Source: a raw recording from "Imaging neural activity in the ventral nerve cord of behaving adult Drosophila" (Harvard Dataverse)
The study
The authors open the dorsal thorax of tethered adult flies to image nerve cord and neck connective neurons by two-photon microscopy while the fly moves on an air-supported ball.

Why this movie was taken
It is one whole trial of many, collected to relate activity of Moonwalker Ascending Neurons (MANs) to behaviour. Genotype MAN>GCaMP6s; tdTomato, adult female; the line labels a dorsal and a ventral pair. Left: x-z cross-section of the neck connective, depth vertical; 0.104 µm/px horizontally, depth scale unknown. Cyan is GCaMP6s (calcium), red is tdTomato (activity-independent), white is both; shared shifts or changes suggest tissue motion, which is not corrected. Spots are not individually identified; fly left/right is unrecorded. Right: simultaneous infrared side view, one snapshot per frame; yellow tint marks pixels that moved during that frame. Black means no video. Steps and walking direction are not resolved. 300 frames, 0.821 s apart, 0-245.4 s, each the mean of 2 scans, smoothed. Air puffs at 22.5, 24.4, 27.6, 33.3, 37.8, 43.6, 111.2, 116.7, 121.3, 124.2, 126.7, 131.6, 134.8 and 153.4 s. No control group.

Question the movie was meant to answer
Does calcium in these axons change over the trial, and how, if at all, does it relate to the fly's movements?

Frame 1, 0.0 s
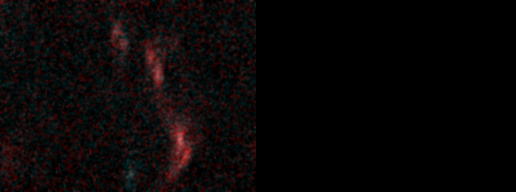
Moonwalker ascending neurons carry signals from the ventral nerve cord, which houses the leg circuits, up through the neck connective to the brain. In earlier work, artificially activating neurons in the moonwalker line made flies walk backward, with the ascending cells thought to help suppress forward walking. What they naturally report is less obvious: leg state, a motor act, or a response to a disturbance such as an air puff. The connective is cut optically across its axons, so a spike burst should appear as rising GCaMP6s within a fibre while tdTomato stays steady. GCaMP6s decays over a second or more, so this trial can reveal activity lasting through a behavioural bout, but not single spikes or step timing.

At the outset, the labelled profiles are mostly tdTomato: a small faint one at one end of the depth range, an elongated one beside it, and a brighter stretch deeper. GCaMP6s is weak in them, consistent with low calcium, though one frame gives no baseline and low expression would look similar. A dim spot near the deep edge leans toward GCaMP6s, but its identity is uncertain. The behaviour video has not begun, so this state cannot yet be tied to rest or movement.

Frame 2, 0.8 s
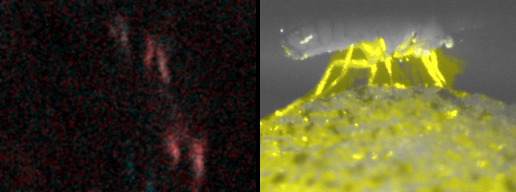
The fly's leg motor circuits are active: as the behaviour video begins, legs along the whole body are moving, the abdomen tip shifts slightly, and the ball's surface moves beneath the legs, which suggests walking or pushing, though its direction cannot be read. The first puff is more than 20 s away, so this movement was not puff-evoked and is probably spontaneous.

The moonwalker axons have barely responded so far. Their profiles are still mostly tdTomato, but GCaMP6s has edged up against it, by roughly half in the middle profile and a third in the deep one. That may be the foot of a calcium rise seen through a slow indicator, so this frame cannot show whether the movement drives them.

The deep stretch has split into two tdTomato profiles and the middle one also looks doubled. Body movement probably displaced the connective between the two averaged scans, so these need not be separate axons.

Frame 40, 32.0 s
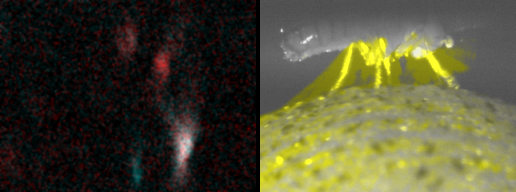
The moonwalker fibres change calcium, and the shallower and deeper profiles do so separately. Within about 3 s of the start, before any puff, GCaMP6s rises at least fivefold relative to tdTomato in all main profiles while the legs and abdomen tip move, so low calcium explains the dim start better than low expression. The deep signal falls by about 10 s, whereas the two shallower ones clear more slowly. A second large shallow burst comes at 19.7 s during leg movement, this time without clear abdomen movement. They are still bright in the nearly motionless fly at 21.3 s because that burst is clearing, so they need not be firing at rest.

This clearance has begun before the first puff at 22.5 s and continues, with a time constant of about 3 s, through two puffs and vigorous movement, so the puffs are unlikely to have caused the dimming. The deep profile gains GCaMP6s only from about 29 s, several seconds into this bout, and keeps it now; the puff at 27.6 s came shortly before, so puff and movement cannot be separated. The groups may be the dorsal and ventral pairs, driven by different inputs.

The deep profile is single when the fly is still, supporting motion as the cause of its doubling. The separate dim deep spot brightens about threefold by 11 s, so it carries a changing signal too.

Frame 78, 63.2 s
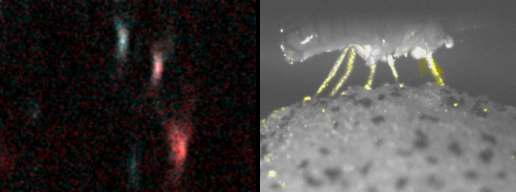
The moonwalker fibre groups are engaged by different episodes, so neither simply follows leg movement. While the fly moved vigorously the deep profile kept its GCaMP6s through 36.9 s, then roughly halved by about 39 s although the fast movement went on, and was mostly tdTomato in the still fly at 42.7 s. A brief vigorous bout from 43.5 s, around the 43.6 s puff, raised it again to a peak at 46.0 s; it then drained over about 5 s of rest. Puff and movement coincide there, so either could have driven it.

The next bout, from about 54 s, is just as vigorous, yet the deep profile stays low for the whole 8 s, a clear exception to any movement rule. Within that bout, at 57.4-58.3 s, both shallower profiles brighten several-fold as the ball slows and the abdomen tip moves, almost 14 s after the last puff, so the drive is probably internal. They have been fading together ever since, mostly during continued movement; by 63.2 s the fly is nearly still. The middle profile looks more tdTomato-rich because it holds more tdTomato, not because it clears faster.

The dim deep spot is stronger in vigorous movement and faint in stillness, following movement better than the main profiles, though tissue shift could contribute.

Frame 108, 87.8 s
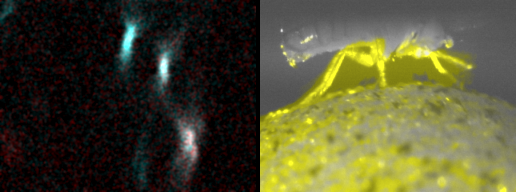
The moonwalker fibres are now recruited in repeated bouts of spontaneous movement, as no puff has come since 43.6 s. At 67.3 s, with only limited leg movement, all three main profiles are mostly tdTomato, and they stay low in the shallower pair through about 2 s of vigorous movement from 68 s. The shallower fibres rise together at about 71, 77-78 and 87-88 s, and each rise starts as the fly moves its abdomen tip along with its legs, as at 57-58 s. Between rises the signal falls, in the still fly at 75.5 s and from 81 s on through renewed walking-like movement at 85-86 s, probably through slow calcium and indicator decay. Tissue shift alone would not raise GCaMP6s relative to tdTomato this way.

The deep profile joins in, relatively more weakly, with peaks near 72, 80 and 88 s, so the groups can be active together. The shallower fibres therefore seem to report a particular act or state involving the abdomen, such as bracing or pushing on the ball, rather than movement intensity. In other recordings moonwalker ascending neurons encode pushing and backward walking, and forward walking more weakly (PMC10076225).

The dim deep spot is brightest at 81-82 s, just after the fly has stopped, so it follows movement only loosely.

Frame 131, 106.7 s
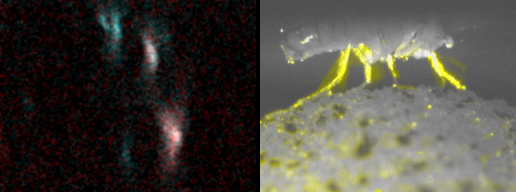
The two moonwalker fibre groups trade activity without a puff, which suggests separate, internally generated drives. Both shallower profiles lose GCaMP6s steadily from about 89 s, although the legs and ball keep moving fast, and are back to mostly tdTomato by about 99 s. Meanwhile the deep profile gains GCaMP6s and holds a high plateau from about 93 to 100 s, then stays moderately raised and fluctuating during continued vigorous movement. It is still bright when the fly pauses at 96-97 s, but the pause lasts under two seconds, so indicator decay could explain that point.

At 105.9-106.7 s leg movement becomes smaller, the ball slows almost to a stop and the abdomen tip moves; both shallower profiles regain GCaMP6s about fourfold within a frame, while the deep one keeps a mixed signal. This weakens the link between shallow-fibre activity and vigorous bouts and strengthens the one with an act that moves the abdomen, whether a push, a brace or a change of posture. The indicator cannot show which came first within 0.8 s. The forked shallowest profile probably reflects tissue motion between averaged scans, but the relative GCaMP6s gain is harder to explain that way.

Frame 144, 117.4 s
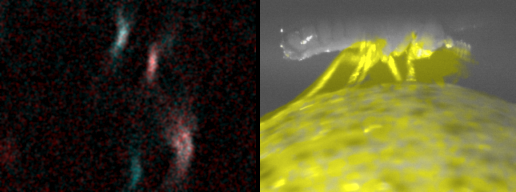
The moonwalker fibres clear one burst and begin another as the fly moves from rest into a puffed bout. While the fly is motionless from 107.5 to 110.8 s, both shallower profiles fall steadily from their peak by nearly half, and the deep one falls to nearly pure tdTomato. A smooth decline like this fits calcium clearing after the act at 106.7 s better than firing sustained by a held stance.

At 111.6 s, 0.4 s after the puff, the legs are already moving fast, but no main profile has gained GCaMP6s. The deep profile then climbs slowly, roughly tripling by 117 s, while the shallower two go on clearing. This slow climb fits a lagged, modest deep response to movement, but the puff could also contribute.

At 115.7 s, with the ball slowed and the abdomen tip and hind legs moving, both shallower profiles turn upward again, a full second before the second puff, so that puff did not start the rise. The shallowest has more than doubled by 117.4 s. The middle gains less and still looks mostly tdTomato, but it rises at the same time, so the two remain recruited together. The dim deep spot also strengthens, though tissue shift may contribute.

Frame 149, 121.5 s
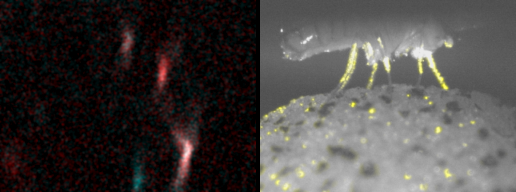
The two shallower moonwalker fibres finish a short, modest burst: the shallowest peaks at about 118 s and the middle, lower throughout, falls with it, both back to near baseline by 121.5 s although the legs keep moving vigorously until 120.6 s. Because the rise had begun before the 116.7 s puff, a motor act explains its start better than a puff response, though the puff could have prolonged it. The two fall in proportion, which gives no sign of separate recruitment.

The deep fibre also loses GCaMP6s by 119.8-120.6 s, as the ball slows and then turns faster again while the legs move. That fits its proposed link to ball movement only loosely.

By 121.5 s, around 0.2 s after the next puff, the fly is nearly still. The deep profile regains its earlier moderate level in this single frame, too early to credit to the puff and within its frame-to-frame fluctuation. The separate deep spot persists here, so it does not simply track movement.

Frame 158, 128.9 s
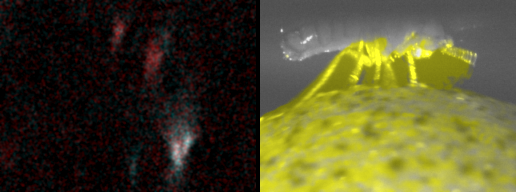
The deep moonwalker fibre is recruited through a sustained bout of fast movement, while the two shallower fibres stay largely out of it. By 122.3-123.1 s, soon after the last puff, the legs and ball are already moving fast, yet the deep profile is mostly tdTomato through 123.9 s. It then more than doubles within about 1.6 s and holds a plateau from 125.6 to 128.9 s. A quick rise followed by a plateau probably reflects firing that continues for as long as the fast movement, balanced by calcium clearance.

The rise becomes visible just after the 124.2 s puff, and another puff comes at 126.7 s, so puff input and ongoing movement cannot be separated. The lag after movement also suggests that the weak deep signal at 120.6 s may have been sampled too early to count against a movement link.

Both shallower profiles remain mostly tdTomato and the abdomen stays still, so neither fast movement nor puffs suffices to drive them. The separate deep spot dips at 128.9 s during vigorous movement, which counts against a strict movement link unless tissue shift moved it.

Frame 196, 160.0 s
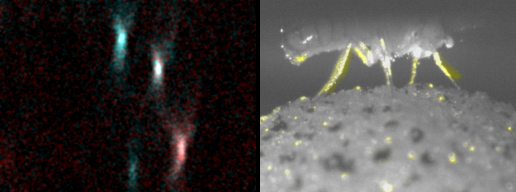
Both shallower moonwalker fibres, quiet through the puff-filled stretch, have been strongly recruited together. Their profiles stay mostly tdTomato through 155.9 s, in stillness and in vigorous movement, including after the 153.4 s puff. They rise from 156.8 s as the ball turns slowly and the abdomen tip moves, reach roughly six to nine times their resting level by 159.2 s, when the legs and ball are moving fast, and are already falling at 160.0 s, when the ball pauses. Again the onset fits an abdomen-moving act such as a push better than fast walking or stillness; a puff effect delayed by more than 3 s is possible but less likely.

The still spell from 132.1 to 137.9 s separates puff from movement: the 134.8 s puff brings only slight leg twitches and no rise in either shallower fibre, while the deep one goes on fading at first. Only the separate deep spot brightens, by about twofold, which one event cannot establish as a puff response.

The deep fibre keeps some GCaMP6s through the bout at 139.5 s and into stillness at 144.4 s, then falls to tdTomato by 149.4 s. It barely rises in more than 2 s of fast movement at 150-153 s, so the lag alone does not explain every silent bout; it gains at 157.6 s, with the shallower pair.

The separate deep spot nearly vanishes at 149.4 s in stillness and is weak at 155.1 s as movement resumes.

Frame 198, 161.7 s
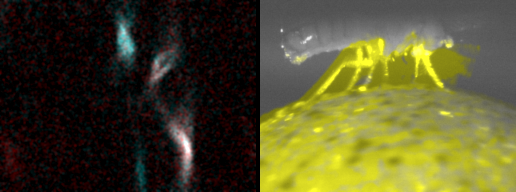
The fly resumes fast movement after a pause of about a second, without a new puff, and the deep moonwalker fibre is recruited again as the shallower burst wanes. By 160.9 s the legs and ball are moving fast, and the deep fibre has gained GCaMP6s relative to tdTomato, a gain it keeps at 161.7 s. This supports a link to fast movement independent of puffs. The rise comes sooner than in the bout at 123 s, perhaps because this is really one bout interrupted by a pause and calcium had not fully cleared.

The shallowest fibre stays rich in GCaMP6s, while the middle one shifts modestly back toward tdTomato. The abdomen tip is still moving, so some shallow firing may continue. Since both shallower fibres rose during the movement before the pause, their activity here cannot be read as preparation for this fast bout.

The middle profile's looped shape at 161.7 s probably reflects tissue motion during scanning, making its dimming less certain as a calcium change.

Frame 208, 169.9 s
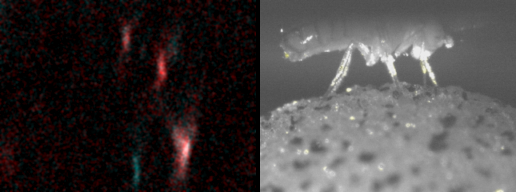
The two shallower moonwalker fibres have probably stopped firing early in this fast bout, and their calcium clears while the legs and ball keep moving and the abdomen stays still. From their peak at 159.2 s both profiles decay with the same time constant, about 3.6 s, reaching near baseline by 168-170 s. The middle one turns mostly tdTomato first, by about 163.3 s, only because it holds more tdTomato against which GCaMP6s is judged; its continued fall confirms that its earlier dimming was not just tissue motion. The matching decay is what two partners with shared drive and similar calcium handling would give. As no puff occurred, the end of the burst is probably internally timed.

The deep fibre instead keeps a moderate, fluctuating GCaMP6s signal through 169.1 s, then moves toward tdTomato by 169.9 s, when the fly stands nearly still. This supports its link to fast movement, although weak firing is hard to separate from residual calcium. The separate deep spot persists into the first moment of stillness, so it does not report movement instant by instant.

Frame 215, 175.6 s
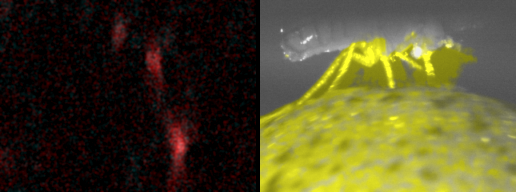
The fly rests for about five seconds and the moonwalker fibres settle to low calcium, then a new fast bout starts without a puff. The deep fibre drains from a mixed signal to mostly tdTomato by 174.0 s while the legs and ball stay still, as expected if its firing stopped with the last bout and calcium then cleared. Both shallower fibres remain mostly tdTomato throughout, so standing still does not itself drive them.

At 175.6 s the legs and ball are moving fast, yet no main fibre has gained GCaMP6s. The shallower pair showed no rise beforehand, so such activity is not a required preparation for movement. The deep fibre's silence could reflect its usual lag; its smeared profile is probably tissue motion.

The separate deep spot fades by 172.4-174.0 s with neighbouring profiles in place, so tissue shift is an unlikely cause. Its earlier persistence into stillness may therefore have been slow decay, reopening a movement link, although its weakness at 128.9 s still argues against one.

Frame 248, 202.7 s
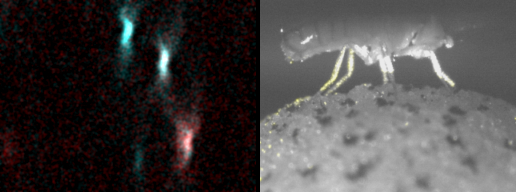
The two shallower moonwalker fibres have fired two strong bursts, each starting as the fly moves its abdomen tip and the ball slows. The first begins at 184.7 s and peaks at 185.5-186.3 s at about eight times the resting level, while fast movement resumes; it decays after that, with a smaller second rise at 189.6 s that has no clear abdomen movement. The second begins at 201.1 s, as the fast bout slows, and is intense by 202.7 s, when the fly is nearly still. The rise therefore starts before the stop, and the burst at 184.7 s led into fast movement instead, so neither stopping nor starting is what these fibres report. No puff has come for 49 s, so the drive is probably internal, perhaps a push or brace in which the abdomen bends.

The deep fibre, silent at 175.6 s, gains GCaMP6s from about 177 s, supporting a lag of one to two seconds. It stays moderate through the bout and peaks at 192.0 s, just as the fly stops, then fades slowly in the still fly, so its brightness at 193.7 s is mostly calcium left from the end of the bout. It rises again in the bout at 199-201 s.

The separate deep spot is strong at 180.6 s but faint at 198.6 s, both during fast movement. The second point comes soon after a rest, so a slow rise could explain it.

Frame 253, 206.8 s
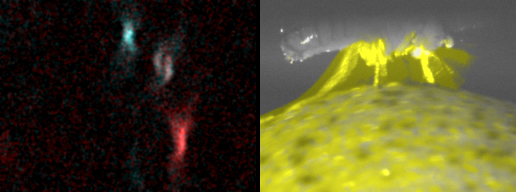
The two shallower moonwalker fibres have probably stopped or greatly reduced firing, and their calcium clears while the fly holds the same stance. GCaMP6s stays near its peak to about 204 s and then falls, with only faint hind-leg movement. Both fibres lose about half of their raised signal by 206.0 s and at the same pace, although the shallowest, with less tdTomato, still looks GCaMP6s-rich. Because the leg positions barely change, a held posture alone does not sustain this activity, unless the fibres adapt. A brief burst around the abdomen-moving act at 201-202 s fits better.

The deep fibre loses its remaining GCaMP6s over the same rest, as expected of residual calcium. At 206.8 s the legs and ball suddenly move fast without a puff, yet it remains tdTomato, consistent with its usual lag. No new shallow rise precedes this start, so the burst seconds earlier is unlikely to be an immediate movement trigger. The middle profile's split at onset is probably tissue motion.

The separate deep spot also fades during stillness, consistent with slow decay.

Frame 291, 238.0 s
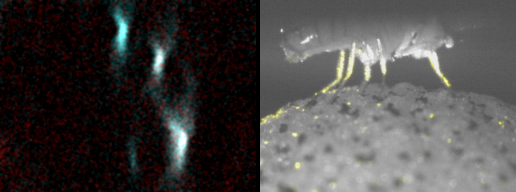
All main moonwalker fibres are now calcium-rich together, with no puff for nearly 85 s, so the drive is probably internal. This argues against strict alternation: the earlier "handovers" need not mean that one group suppresses the other.

The fast movement from 206.8 to 222.4 s, broken by brief slower moments, came first. Both shallower fibres cleared to mostly tdTomato, apart from a small bump near 220 s, while the deep one gained only moderate GCaMP6s, again supporting a lagged link to movement. By 227.3 s the fly was motionless and all three were mostly tdTomato, so rest alone drives none of them.

The shallower pair then fired two separate bursts. One began at 230.6 s and peaked at 231.4 s, then fell almost to baseline by 236 s although the legs and ball kept moving. The other began at 237.2 s, with the ball almost stopped, and is stronger now, at 238.0 s. Both began with clear movement of the abdomen tip, which ties them to that act, whether or not the ball turns much. The deep fibre rose with movement from about 229 s and jumps to one of its highest levels with the second burst, so it can share this drive.

The separate deep spot is visible in the bouts and nearly absent at rest, favouring a movement link here.

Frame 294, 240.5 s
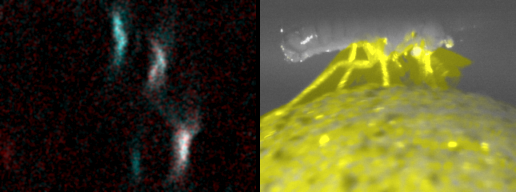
The moonwalker fibres lose the calcium they had in common as the fly starts a fast bout without a puff. At 238.8 s the legs and ball already move fast, with all three main profiles still GCaMP6s-rich. By 240.5 s the two shallower fibres have each lost about a fifth of their raised signal, at the same pace; the middle looks more tdTomato-rich because it holds more of that label. The deep fibre falls faster, by about 40% between 238.8 and 239.7 s. This matches two shallower partners clearing together after their burst and a deep fibre with its own time course. The looped shallowest profile at 239.7 s is probably tissue motion, but tdTomato persists where GCaMP6s falls, so the calcium loss is likely real.

The deep fibre falls during fast movement, so such movement does not immediately sustain its firing. Calcium left from earlier firing may be clearing before its usual lagged rise, which has not yet appeared.

The separate deep spot strengthens slightly, fitting a movement link, though tissue shift could contribute.

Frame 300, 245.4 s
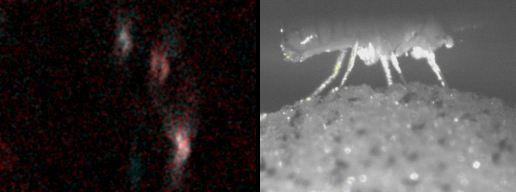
The fly stops abruptly, and the moonwalker fibres clear their calcium as the trial ends. The legs and ball move fast until about 242 s but are nearly still from 242.9 s. No shallow GCaMP6s rise accompanies this halt and the abdomen tip does not move, so stopping alone does not drive these fibres. Both shallower fibres drain together to about a quarter of their raised signal at 238.0 s; the middle looks mostly tdTomato sooner, and the shallowest mixed, because their tdTomato levels differ.

The deep fibre regains some GCaMP6s at 241.3 s, fluctuates, holds it into early rest and declines by 245.4 s without reaching baseline, consistent with a lagged response followed by decay. tdTomato stays steady overall, so the fall is calcium loss. The separate deep spot strengthens during movement and fades within seconds of rest, fitting a movement link here.

Across the trial, calcium clearly changes: the deep fibre loosely follows fast movement with a lag, whereas the shallower pair fires together in bursts that usually begin when the fly moves its abdomen, often as the ball slows, rather than with movement itself.

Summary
Moonwalker ascending neurons carry nerve cord signals to the brain, and here their axons are recruited in separable bouts rather than as one unit. Calcium is low at 0.0 s and rises at least fivefold in all main profiles within about 3 s. The two shallower fibres behave as partners: they rise together (correlation 0.96) in bursts starting near 2, 20, 57, 71, 77, 87, 106, 116, 157, 185, 201, 231 and 237 s. They usually clear together with a time constant of about 3 to 5 s, even during continued walking-like movement (161.7-168.3 s). Most bursts begin as the fly moves its abdomen tip, often with the ball turning more slowly than in fast bouts. The deep fibre gains GCaMP6s relative to tdTomato during many fast bouts (32.0, 124.8-128.9 s), often one to several seconds after movement starts, and drains during rest (169.9-174.0 s). All three can be active together (238.0 s), so one group need not silence the other. By 245.4 s the fly is nearly still and calcium is falling.

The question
The movie answers in part. Calcium clearly changes: GCaMP6s rises and falls several-fold against steady tdTomato, which tissue motion alone would not readily produce (compare 0.0, 202.7 and 245.4 s). The shallower pair does not encode movement as such: it is equally high, on average, in stillness and in fast movement, and it is silent through whole vigorous bouts (125-131 s). Its rises are instead locked, within one 0.8 s frame, to visible abdomen movement: 13 of 14 such episodes bring a clear or further rise, far more than chance alignment gives. The 19.7 s burst and a few small rises lack it. The deep fibre loosely follows fast movement, with exceptions: it stays low through 8 s of vigorous movement at 54-62 s and nearly so at 150-153 s. Puffs are not necessary, and the one puff given to a fly that stayed almost still (134.8 s) raised none of the main fibres. Sampling at 0.8 s, slow indicator decay and unresolved steps leave order and cause open.

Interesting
1. The shallower fibres fire around an act that bends or extends the abdomen tip, with the legs moving and the ball often slowed. This could be pushing against the ball or a start of backward stepping; in other recordings these neurons encode pushing and backward walking, and forward walking more weakly (PMC10076225). A second trial of this fly shows the same coupling, whereas another fly shows similar bursts with little visible abdomen movement, so the abdomen may accompany the act rather than define it. Confidence is high for the timing in this fly, low for the act. Full-rate video with ball rotation and leg and abdomen tracking would test it.

2. The shallower two are probably the left and right members of one pair, likely the dorsal one. In two trials of another fly, where four profiles are visible, the upper two are similarly matched (correlation 0.93-0.95) and the lower two are not (0.05-0.12). The middle fibre seems to clear first only because it holds more tdTomato. Confidence is moderate; labelling single cells in the same preparation would confirm it.

3. The separate deep spot has GCaMP6s with little tdTomato, tends to rise in movement and fade over seconds of rest, and is not explained by the measured in-plane shift of the tissue. It brightened after the 134.8 s puff with hardly any leg movement. It may be another axon with its own drive, including a possible puff input. Confidence is low from one event; repeated puffs in still flies and volumetric imaging would test it.

